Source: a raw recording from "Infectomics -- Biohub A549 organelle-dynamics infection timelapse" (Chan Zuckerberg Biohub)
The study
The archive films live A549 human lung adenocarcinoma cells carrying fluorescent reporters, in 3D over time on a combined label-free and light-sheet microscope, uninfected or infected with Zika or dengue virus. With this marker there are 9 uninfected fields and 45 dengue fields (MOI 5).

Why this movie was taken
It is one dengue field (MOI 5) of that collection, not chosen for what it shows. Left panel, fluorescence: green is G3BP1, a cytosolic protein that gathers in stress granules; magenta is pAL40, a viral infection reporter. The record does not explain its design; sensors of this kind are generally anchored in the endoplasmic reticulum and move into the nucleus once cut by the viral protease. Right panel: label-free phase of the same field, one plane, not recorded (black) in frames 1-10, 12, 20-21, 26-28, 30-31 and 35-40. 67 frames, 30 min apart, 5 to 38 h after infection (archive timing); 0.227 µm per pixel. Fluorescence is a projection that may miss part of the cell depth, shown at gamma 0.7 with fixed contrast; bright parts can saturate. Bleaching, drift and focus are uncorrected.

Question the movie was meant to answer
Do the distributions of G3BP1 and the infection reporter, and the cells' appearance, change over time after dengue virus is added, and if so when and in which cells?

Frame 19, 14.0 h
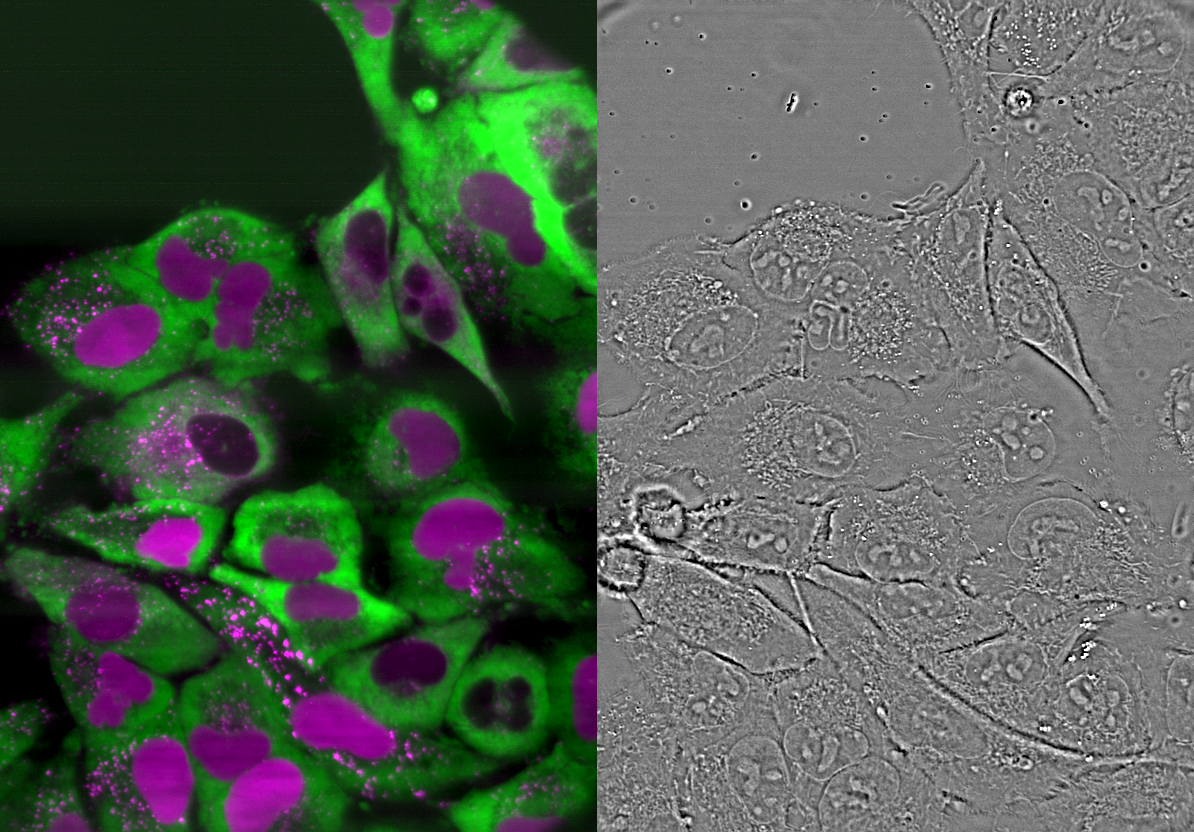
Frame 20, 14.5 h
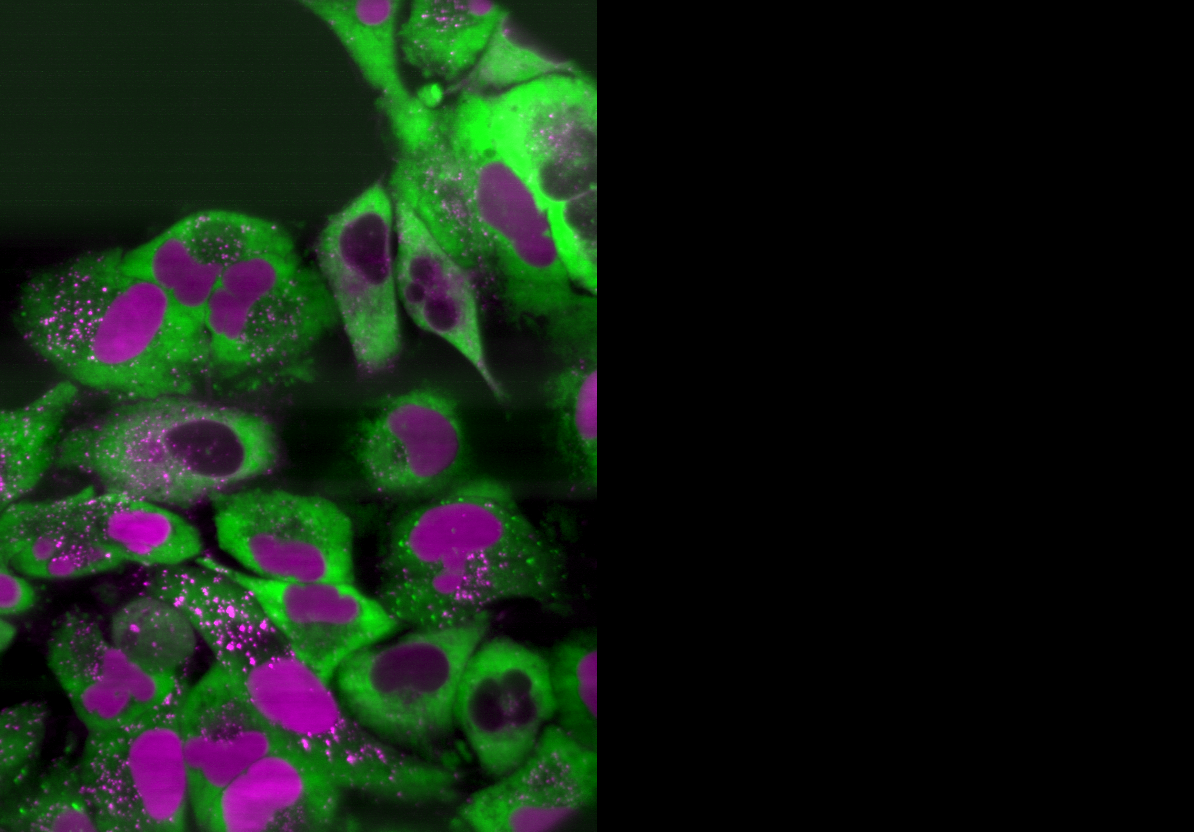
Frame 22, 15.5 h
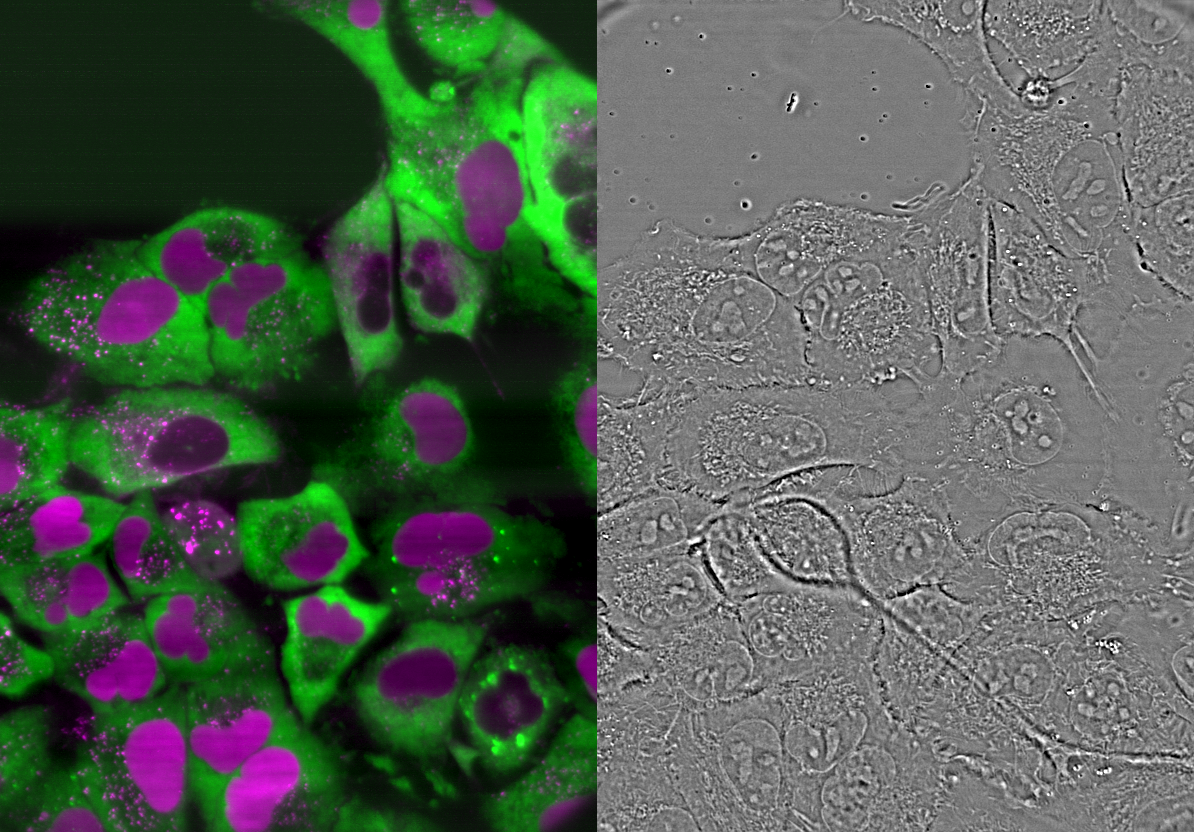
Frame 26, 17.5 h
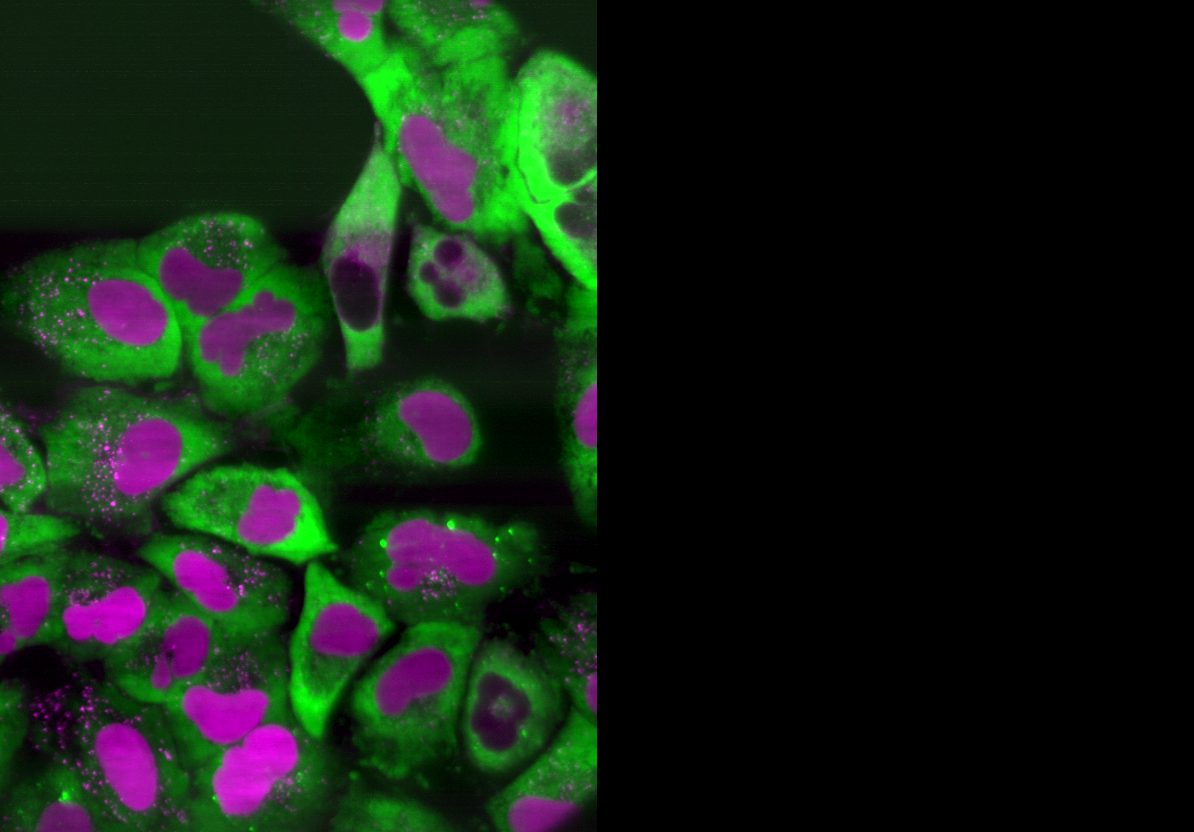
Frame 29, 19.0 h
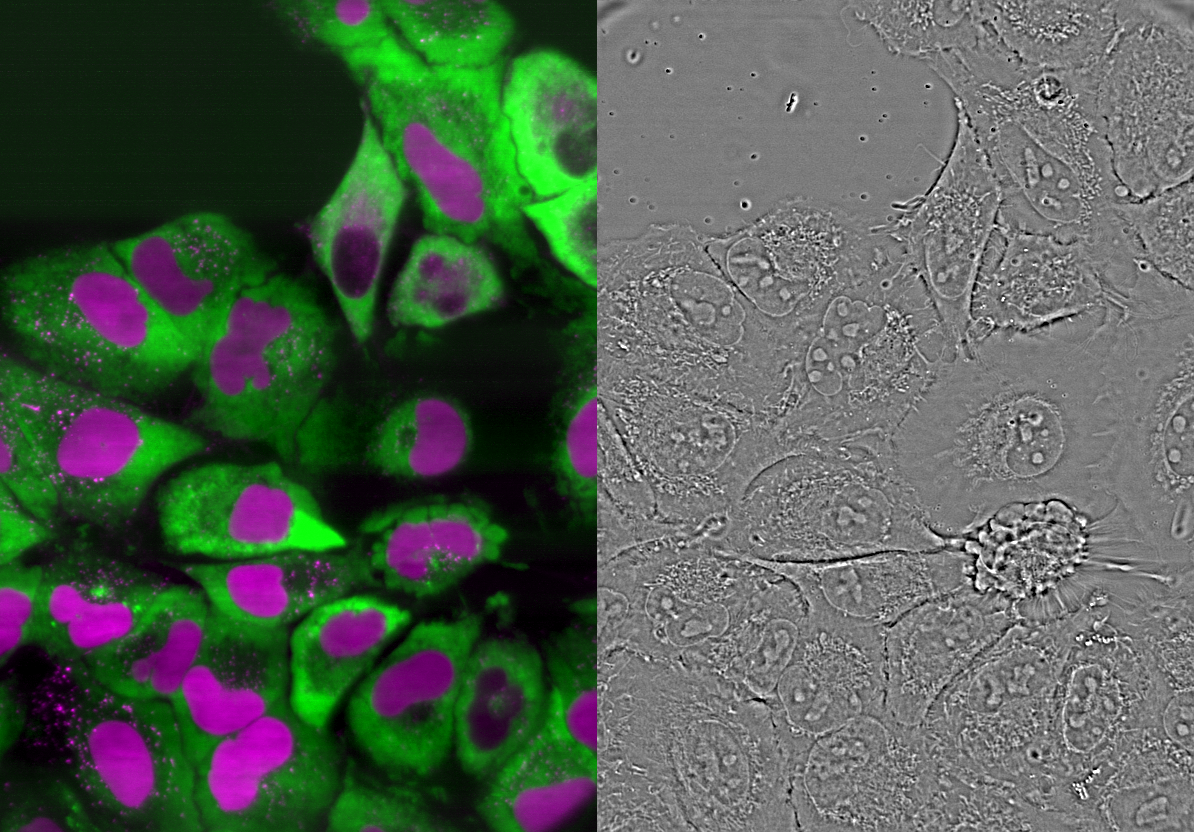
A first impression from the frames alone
The two neighbors that collapse together appear to be sisters born at about 12.5 h. Seen in frames: the binucleate cell that rounds at 11.5-12 h leaves two daughters with irregular nuclei, and these appear to be the two cells that stay in contact, build perinuclear G3BP1 patches, keep relatively dim nuclear pAL40 and both collapse between 31 and 32 h. The large non-sister cell touching them survives to 38 h. Inference: after roughly 19 h of separate life they die within about an hour of each other, which suggests inherited death timing, as known for sisters in other death settings. A local signal passing between the two is the alternative, but the large neighbor's survival argues against simple spread by contact.

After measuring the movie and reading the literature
Infected sister cells died together, but others didn't
Two sister cells born from one dividing dengue-exposed cell collapsed within an hour of each other about 19 hours later, but in four of the five sister pairs traced with a death one sister was dead while the other was still alive at the end, and two pairs of cells that were not sisters died just as closely together, so this one case is not evidence for an inherited time of death.

The claim that needs a test first, inherited death timing, came out against: only one of five traced sister pairs with a death was synchronous. The proper test, a censoring-aware correlation over many sister and non-sister pairs, could not be run here.

What is seen holds. A binucleate cell, present from the start, rounds at 11.5 h, is in mitosis at 12.0 h and has become two daughters with lobed nuclei at 12.5 h. They were followed at one- to two-frame steps, in contact. The upper one collapses between 31.0 and 31.5 h and the right one between 31.5 and 32.0 h, in fluorescence and phase. Their nuclear reporter signal is alike and mostly 0.5-0.75 of that in the large touching neighbour, which is still present at 38 h. The perinuclear G3BP1 patch is shared by that unrelated survivor. Only the right sister visibly vacuolated, for about 3 h, before collapse. The fluorescence projection and the single phase plane may hide vacuoles, but cannot produce a division or a collapse seen in both channels; 30-min sampling limits the gap to under 1 h.

Four other pairs split. In the main movie one daughter collapses by 36.5 h while its touching sister is alive at 38 h. In A2 one pair splits by at least 5 h and another by at least 2.5 h. In A3 a pair splits by at least 5 h; one of its daughters mingles with similar cells, so that track is the weakest. Two sets of non-sisters in A2 collapse equally close in time: two cells already separate before the relevant division, in the same 30-min interval (a gap separates them just before), and two touching cells one frame apart. Earlier kinship, before filming, is unknown.

Some measurements lean the other way. The second main pair gained G3BP1 puncta and vacuoles at nearly the same times. A B3 pair vacuolated within about 1-2 h and both survived, and pairs without a death were not counted. An illustrative model with assumed numbers gives 3-4% per pair for a 1-h coincidence, so one in five is slightly more than pure chance. A loose correlation over hours therefore remains possible, as is known for cisplatin-treated cells (PMC6299096), with shared death modality for A549 sisters in a toxin (PMC6039982). I found no dengue report; the record has no paper.

Conclusion: true sisters and one true near-synchronous collapse; cause untested, general rule not supported.

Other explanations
1. Inherited death timing tight to about 1 h as a general rule: 1 of 5 traced pairs fits, 4 of 5 do not. About 3%. 
2. Weak sister correlation over several hours: not excluded, about 20%. For: both daughters of the second main pair gained G3BP1 puncta at about frames 40-41 and vacuoles at about frames 48-51, and the B3 pair vacuolated close together. Against: gaps of at least 5 h in two pairs. 
3. One dying cell triggers or disturbs its neighbour: about 13%, untested. For: the touching A2 non-sisters; in the focal case a motile cell moves over the upper sister at frames 52-54. The other A2 coincidence shows a gap between the cells at frame 56, so contact is not seen there. Against: the large neighbour touching both focal cells survives, and the A3 survivor was touching the group at its sister's death. One survivor does not rule out a signal that acts only on susceptible cells. 
4. Tracking error or imaging artefact: under 2%; division and collapses are in consecutive frames and the collapses are in both channels.

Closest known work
Nearest: PMC6299096 (opened): HCT116 cells in cisplatin; sister apoptosis times correlate, rho about 0.64 in 93 pairs, and unrelated cells at similar distance do not share fate to the same degree. Same: sisters, time to death, proximity control. Differs: drug, not virus; a correlation over many pairs. 
PMC6039982 (opened): A549 cells in yessotoxin; sisters tend to die by a similar modality and can share vacuoles. Same cell line; differs: toxin. In the focal pair vacuolation before death differed. 
PMC9640912 (abstract; opened, word search for daughter, sister, division, death, vacuol gave no match): live dengue protease reporter in single cells; no sister analysis found. 
Searches on sister death timing in virus infection found no direct report. Sister-synchronous TRAIL apoptosis (2009) is recalled only; not returned. What is left as new: one concordant and four discordant sister pairs under dengue, an anecdote.

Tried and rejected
Automated nuclear segmentation: nuclei of the three touching cells merge at frames 36-46 and 50-54, so only separated frames or hand-placed points were used. Some hand-placed points fell off the nucleus (below 0.07, or high green) and were ignored. A full death census and permutation test were not done; the hazard figures use assumed counts. Early or crowded divisions in B2 and B3 were not traced.

